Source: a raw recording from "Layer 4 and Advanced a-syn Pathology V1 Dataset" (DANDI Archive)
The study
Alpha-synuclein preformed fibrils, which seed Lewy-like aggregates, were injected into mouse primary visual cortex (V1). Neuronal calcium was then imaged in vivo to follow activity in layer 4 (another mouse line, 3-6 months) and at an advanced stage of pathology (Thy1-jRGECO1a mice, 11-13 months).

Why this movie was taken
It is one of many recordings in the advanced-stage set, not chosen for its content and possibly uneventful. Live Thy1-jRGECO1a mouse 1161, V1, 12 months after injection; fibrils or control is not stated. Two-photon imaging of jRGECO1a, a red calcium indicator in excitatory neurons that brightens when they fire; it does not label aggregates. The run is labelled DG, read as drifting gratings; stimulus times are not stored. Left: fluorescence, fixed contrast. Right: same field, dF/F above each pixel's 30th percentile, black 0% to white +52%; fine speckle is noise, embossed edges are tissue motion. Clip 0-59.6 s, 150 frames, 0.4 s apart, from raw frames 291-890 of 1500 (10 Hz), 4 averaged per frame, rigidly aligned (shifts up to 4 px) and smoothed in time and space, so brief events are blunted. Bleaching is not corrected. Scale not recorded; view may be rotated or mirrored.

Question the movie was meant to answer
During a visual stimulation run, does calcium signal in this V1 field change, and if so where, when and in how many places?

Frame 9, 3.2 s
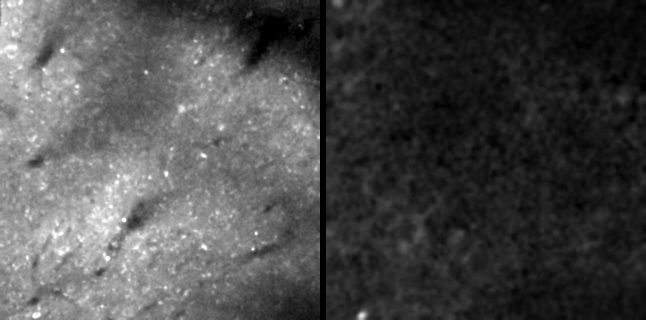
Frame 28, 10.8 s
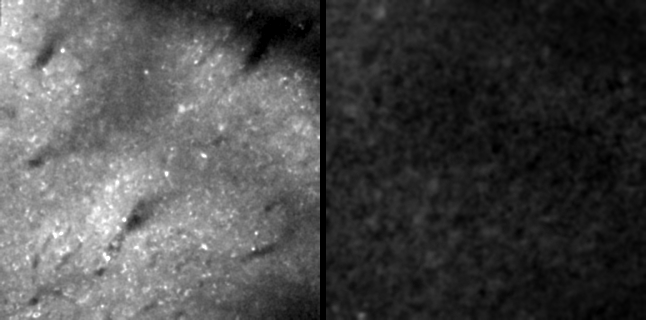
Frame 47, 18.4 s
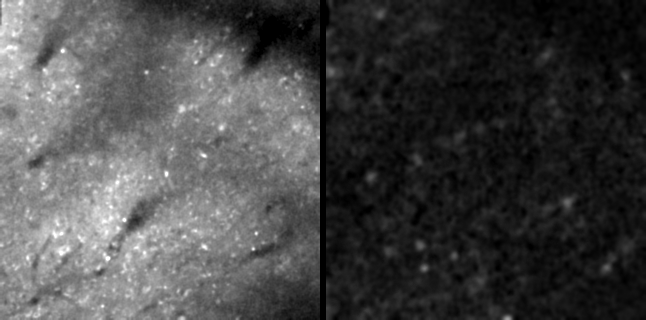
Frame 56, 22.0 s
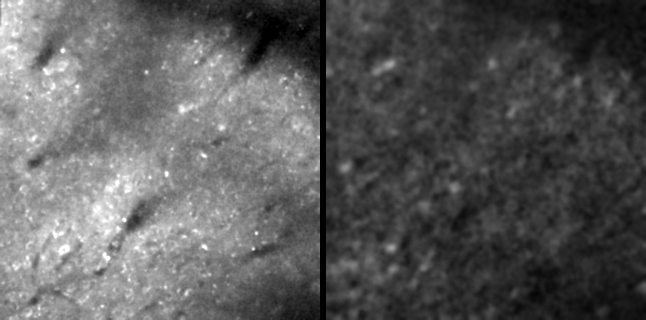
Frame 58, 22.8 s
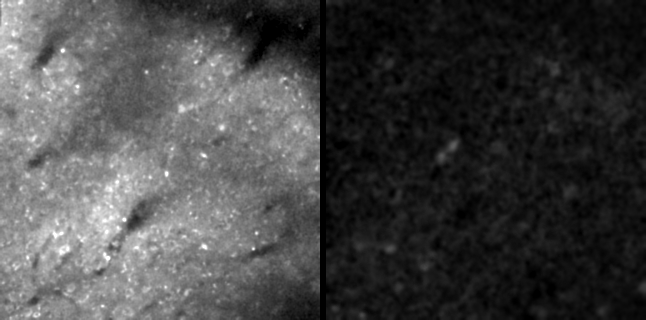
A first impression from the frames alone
One neuron fires on a strict 4 s clock, mostly while the surrounding network is quiet. The earlier notes follow this soma from 2.8-3.2 s, then 7.2, 11.2, 15.2, 19.2, 23.2 s and on to 59.6 s. Its bouts stay about 4.0 s apart and mostly fall in the neuropil trough. It holds its phase even where the shared volleys are weak or shifted (36-42 s), although its amplitude varies (weak at 43.2 and 55.2 s). Most cells here join only some volleys, so a cell active on every cycle in the opposite phase is unusual. It could respond to grating offset or gray screen, be suppressed during gratings, or prefer a stimulus phase common to all directions. The 4 s clock is seen in the frames; the stimulus link is inference. The cell sits at the image edge, where alignment shifts could move it in and out of view.

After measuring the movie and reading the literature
One V1 neuron fires between its neighbours' responses
In one mouse's visual cortex, one neuron lit up in all 14 complete 4-second cycles of a one-minute clip, 1 to 2 seconds after most of the surrounding tissue, as a cell might that responds when a repeating visual stimulus ends or is absent, though no stimulus times were available to test this.

The test that would settle the meaning, aligning this cell to the stimulus, cannot be run: no stimulus times are stored and no grey-screen movie was offered. What follows concerns one neuron in one minute of recording.

The observation is real. A ring-shaped soma near the lower border brightens in 14 of 14 complete 4 s cycles, read directly from fluorescence without background subtraction. Windows at the network's phase catch 3-5 of 14. Because I chose the phase after seeing the data, I fixed it on the first half of the clip: it predicted 7 of 8 bouts in the second. Shuffling the intervals between peaks gives p=0.009. The fitted period is 3.99 s, from the background-subtracted trace.

Lateral tissue movement does not explain it, since residual shifts are at most a quarter pixel and regressing them out changes little. Nor does light from surrounding tissue: the component with the cell's timing is positive only in the soma and negative from 4 pixels outward. Averaging and smoothing limit timing to about 0.4 s but would not create a soma-only rhythm. Movement in depth cannot be measured.

Several results narrow the story. The cell is not a mirror image of the network; their raw traces correlate weakly and positively (0.18-0.32). Its lag grows from about 1.2 to 2.1 s, mostly because the network's timing shifts. Without subtraction the 4 s rhythm is only 0.23-0.44 of its variance. It is also not unique in the field: a dim spot 27 pixels away, not clearly a soma, keeps the same timing in 13 of 14 cycles.

Repetition is weak. Of five other movies, one from the same mouse has two spots with suggestive timing (11 and 12 of 14 cycles; 6 and 8 of 8 held out), but shuffles are not significant (p=0.09 and 0.15). A movie with a strong 4 s network rhythm has no such uncorrected spot, and the candidate in another mouse has different timing.

The 4 s network component is largest in four of six movies, from two mice. This suggests that the clock is the stimulus programme, so the cell's regularity needs no pacemaker. An offset response, or suppression during the grating, is my preferred inference (about 70%). A late or slow response to the grating itself remains open (about 20%).

Such cells are known. PMC7591255 says that 1-5% of visual neurons are suppressed by all gratings and measures them by cell class in mouse V1. What is left as new is one further example in a mouse whose injection is unknown. Nothing ties it to synuclein. I rate it a well-measured but ordinary finding.

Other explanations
1. Delayed, slow or phase-preferring response to the stimulus itself, or an onset cell if the network peak is the offset response. Seen for it: drifting lag of 1.2-2.1 s and positive raw correlation. Not excluded. About 20%.
2. False antiphase from neuropil subtraction or baseline. Against: the uncorrected peaks, 14/14, and the positive soma-only component. About 1% for this soma; live for the weaker spots.
3. Motion, edge fill or focus. Against: shifts at most 0.25 px, regression has little effect, surround is negative. Stimulus-locked axial motion cannot be measured. About 3%.
4. Intrinsic pacemaker or pathological rhythm. For: the cell keeps its phase more steadily than the network. Against: the network in another mouse shares 4.0 s. About 4%.
5. Other periodic event (locomotion, equipment). No behaviour data. About 2%.

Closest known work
Nearest: PMC7591255 (opened by passages). Two-photon mouse V1, gratings 2 s on and 1 s grey. It says a small consistent fraction (1-5%) of visual neurons is suppressed by all the (typically high-contrast) gratings, plots the suppressed fraction for each Cre line (excitatory lines were imaged), and names VIP cells as a major source. Same: a minority of cells active in the blank. Differs: logged stimuli, GCaMP6f, no synuclein. Left as new: only this one example, in a synuclein-study mouse of unknown group.
PMC9072422 (passages): ON/OFF cells cluster in mouse V1; sparse noise, not gratings.
PMC5519560 (passages): reliable grating-driven neuropil; no antiphase cells in the passages read.
PMC8643497 (passages): cortical imaging after synuclein seeding; no grating result in the passages returned.
PMC6971207, PMC7092962, PMC7237886, PMC10823231, PMC12893793 (passages): no matching result in what was returned.

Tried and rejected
Motion as the source. Edge fill. Halo from surrounding tissue. Neuropil subtraction as the source for the main soma. Chance spectral peak: 0-1 maxima above 0.25 at each of eight neighbouring frequencies, against hundreds at 4 s. A repeating amplitude sequence over 1-8 cycles: none. Dropped after rechecking: that the class recurs wherever the network rhythm exists (rec_16238494 contradicts it), that rec_16238435 partly repeats it, and that the spot at x=9 is a proven neuron.
Processing: 4-frame averaging, 1-2-1 temporal and 0.8 px spatial smoothing, alignment and the 40% excerpt blur bouts and limit timing to about 0.4 s. None would create a soma-only 4 s rhythm, but the clip's 60 s happens to hold exactly 15 cycles, and the other 900 raw frames were not seen. The right-panel percentile baseline was not used for the trace. Edge position means part of the surround is missing, and a single plane cannot exclude axial motion.

